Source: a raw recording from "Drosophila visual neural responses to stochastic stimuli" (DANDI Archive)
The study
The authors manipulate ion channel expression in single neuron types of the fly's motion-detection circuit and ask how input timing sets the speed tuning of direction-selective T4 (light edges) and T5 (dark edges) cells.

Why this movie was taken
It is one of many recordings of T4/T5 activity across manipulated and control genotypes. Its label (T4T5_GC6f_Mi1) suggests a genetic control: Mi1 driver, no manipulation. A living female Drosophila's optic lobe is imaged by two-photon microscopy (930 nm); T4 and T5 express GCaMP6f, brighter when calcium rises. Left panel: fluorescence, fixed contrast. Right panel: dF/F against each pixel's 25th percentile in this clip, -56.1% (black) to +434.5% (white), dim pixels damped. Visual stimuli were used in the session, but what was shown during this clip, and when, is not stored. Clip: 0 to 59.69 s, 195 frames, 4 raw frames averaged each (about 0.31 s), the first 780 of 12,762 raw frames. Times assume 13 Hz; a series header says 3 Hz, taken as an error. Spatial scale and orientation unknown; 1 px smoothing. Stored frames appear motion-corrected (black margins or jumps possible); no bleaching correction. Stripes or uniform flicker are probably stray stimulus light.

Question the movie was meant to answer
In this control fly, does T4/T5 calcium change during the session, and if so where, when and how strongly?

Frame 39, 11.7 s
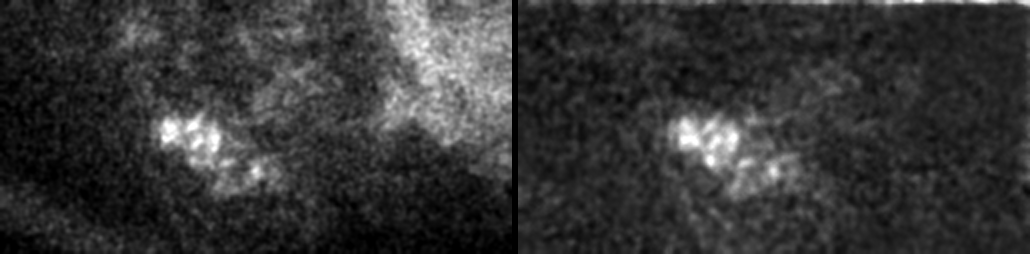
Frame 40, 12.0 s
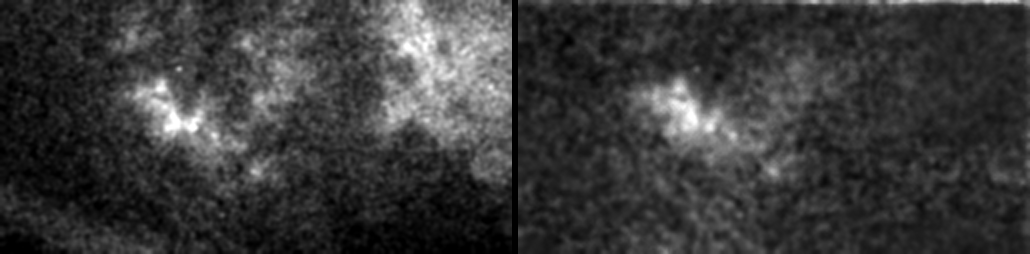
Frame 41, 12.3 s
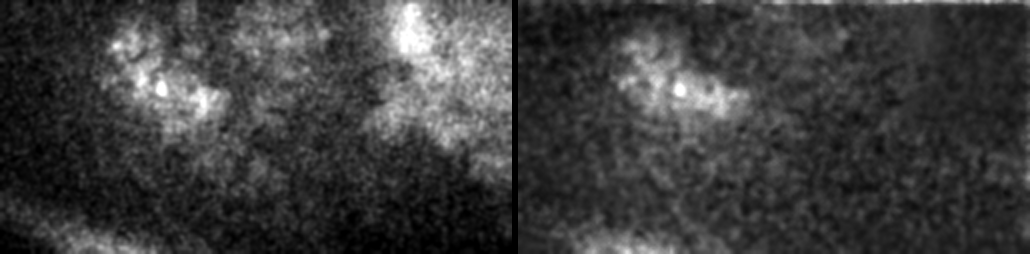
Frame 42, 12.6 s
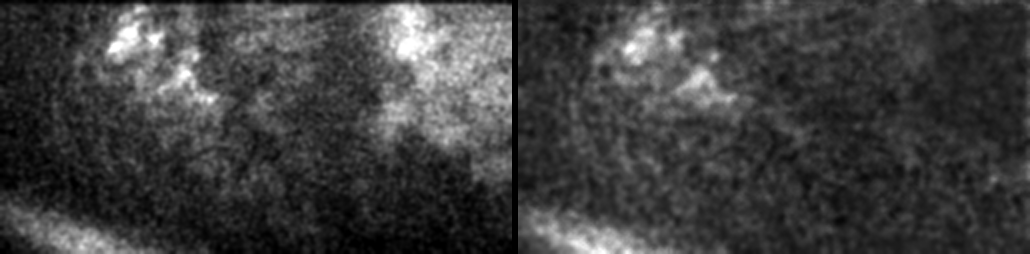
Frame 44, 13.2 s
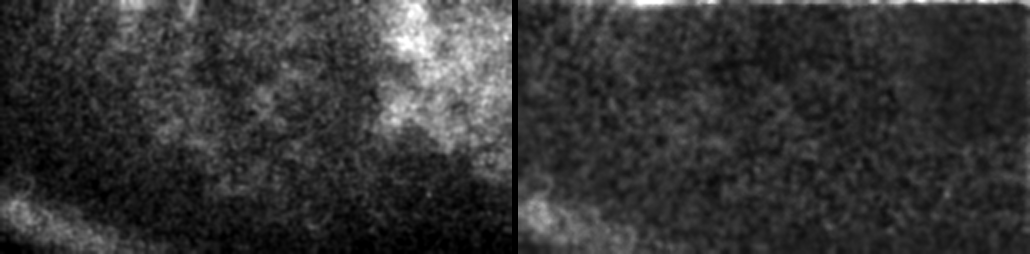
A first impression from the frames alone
The strip joins only alternate waves, and its own wave reverses direction with the neuropil wave. Seen: the strip more than doubles in raw brightness with the first and third waves, and its peak moves along it in opposite orders, while it rises little or not at all with the second and fourth. Known: T4 prefers light edges and has dendrites in medulla layer 10. Inference: the strip is a polarity-selective compartment, perhaps T4 dendrites, so one field could separate ON from OFF signals without separate drivers. Only two examples of each kind exist, and polarity is tied to wave order.

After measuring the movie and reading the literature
A fly-brain strip favours brightening edges
In one fly, a thin strip at the image corner lit up in both waves that came with a brightening screen and in neither that came with a darkening one, while the tissue beside it answered all four, as expected if the strip holds the dendrites of the light-edge cells (T4).

What could not be tested comes first: there is no z-stack to name the layer, no stimulus log, no later cycle, and the source paper could not be read. There are two events of each kind in one fly.

T4 and T5 are the fly's first direction-selective cells. T4 answers brightening edges and has dendrites in the innermost medulla layer; T5 answers darkening edges and has dendrites in the lobula. Both send axons to the lobula plate, which should therefore answer both polarities, while a dendrite layer should answer one.

The strip joined 2 of 2 odd waves (+156%, +207%) and 0 of 2 even waves (+9%, +14%, within its quiet fluctuations), while the neuropil answered 4 of 4. All 10 strip segments have an index of 0.70 or more, and none of 51 neuropil tiles exceeds 0.37. The even edges did not simply miss that part of the visual field: all 6 neuropil tiles that share the strip's timing in the odd waves also answer both even waves. The peak runs along the strip in opposite orders in waves 1 and 3, but the wave-3 half-rise does not, and this is one event each.

Polarity comes from stray light. In 4 of 5 other movies the background is raised after odd waves and lowered after even ones, almost equally in dark and bright pixels. In the main clip this signal is weak: the first dark interval falls only part-way and brighter pixels go the other way. The reading rests on the shared schedule. Since waves 1 and 2 share a direction and 3 and 4 the other, the strip follows polarity, not direction.

Averaging four raw frames and smoothing could not create a response present in odd and absent in even waves, but they limit the order result to one or two frames. The dF/F panel was not used. Stored motion correction could shift the plane; frame shifts occur near the even waves, yet the strip stayed at its normal baseline. The excerpt explains the small counts.

I commit to T4 dendrites at 0.75; the layer is inferred. Two other flies have a small ON-only corner, but their neuropil is also ON-biased, so they do not cleanly replicate the contrast.

The strip also rises at 8.6 and 57 s, without order, so 'only alternate waves' is incomplete; the cause is unknown.

The nearest paper opened, PMC7069908, already states that T4 is ON-selective with dendrites in layer 10. Nothing is left as new biology: this is an expected result, seen within one field.

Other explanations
1. Another ON-only profile (T4 axon tract, other ON neuron): 0.15. For: an ON-selective fibre bundle in rec_15982563. Against: smooth continuous strip beyond a dark gap, with peaks ordered along it. Not excluded without a z-stack.
2. Mi1 terminals with leaked indicator: 0.04. For: Mi1 is an ON cell ending in layer 10. Against: ON-only corners in 2 flies whose labels carry no Mi1 driver, if they are the same layer.
3. Even edges missed the strip's part of visual space: 0.03. Against: 6 of 6 tiles with matching timing answer both even waves.
4. Stray light or scatter: 0.01. Against: strip rises about 280 units and falls in 2 s; the plateau is about 10 units here; equally bright even neuropil waves leave the strip flat.
5. Focus or motion: 0.03. For: a baseline dip at 26-28 s and frame shifts of 2-5 px around 25 and 46-48 s, at or near the even waves. Against: strip baseline is normal at both even waves, so it was in view.
6. Chance alternation: not excluded by counts alone, since there are only 2 events of each kind in one fly.

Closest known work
Nearest: PMC7069908 (opened), a review. T4 cells respond selectively to moving ON edges, T5 to OFF edges (after Maisak et al. 2013); T4 connects medulla layer 10, and T5 the posterior lobula layer, to the lobula plate. Same: polarity split and anatomy. Differs: T4 and T5 were separated by specific drivers, not by compartment in one mixed field.
PMC5582866 (opened): T4 dendrites in the most proximal medulla layer, T5 in the lobula; T4 ON, T5 OFF. The passages read show no dendritic strip imaged beside the lobula plate.
PMC13211874 (opened): GCaMP6f in T4/T5 and ON-edge responses of C2 and C3, which arborise in layer 10 among others. Different cells and question.
PMC4978522 and PMC5047565: abstracts only.
Left as new: nothing about the biology; only this example, and the reading of stimulus polarity from stray light in these files.

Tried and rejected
Factorisation did not isolate a full strip elsewhere, only small corners. Registration failed on a library argument and was rerun. A complementary OFF compartment was tested: a faint band left of the neuropil has index -0.50, but some neuropil tiles reach -0.45, so it is not claimed as T5 dendrites. The 48.6 s self-similarity of the strip (r 0.92) rests on 37 overlapping frames that contain only the hump, and the neuropil gives -0.12 at that lag; it supports repetition of the hump only, not of the waves. Literature searches found no direct match; the tenth-search limit then stopped another.

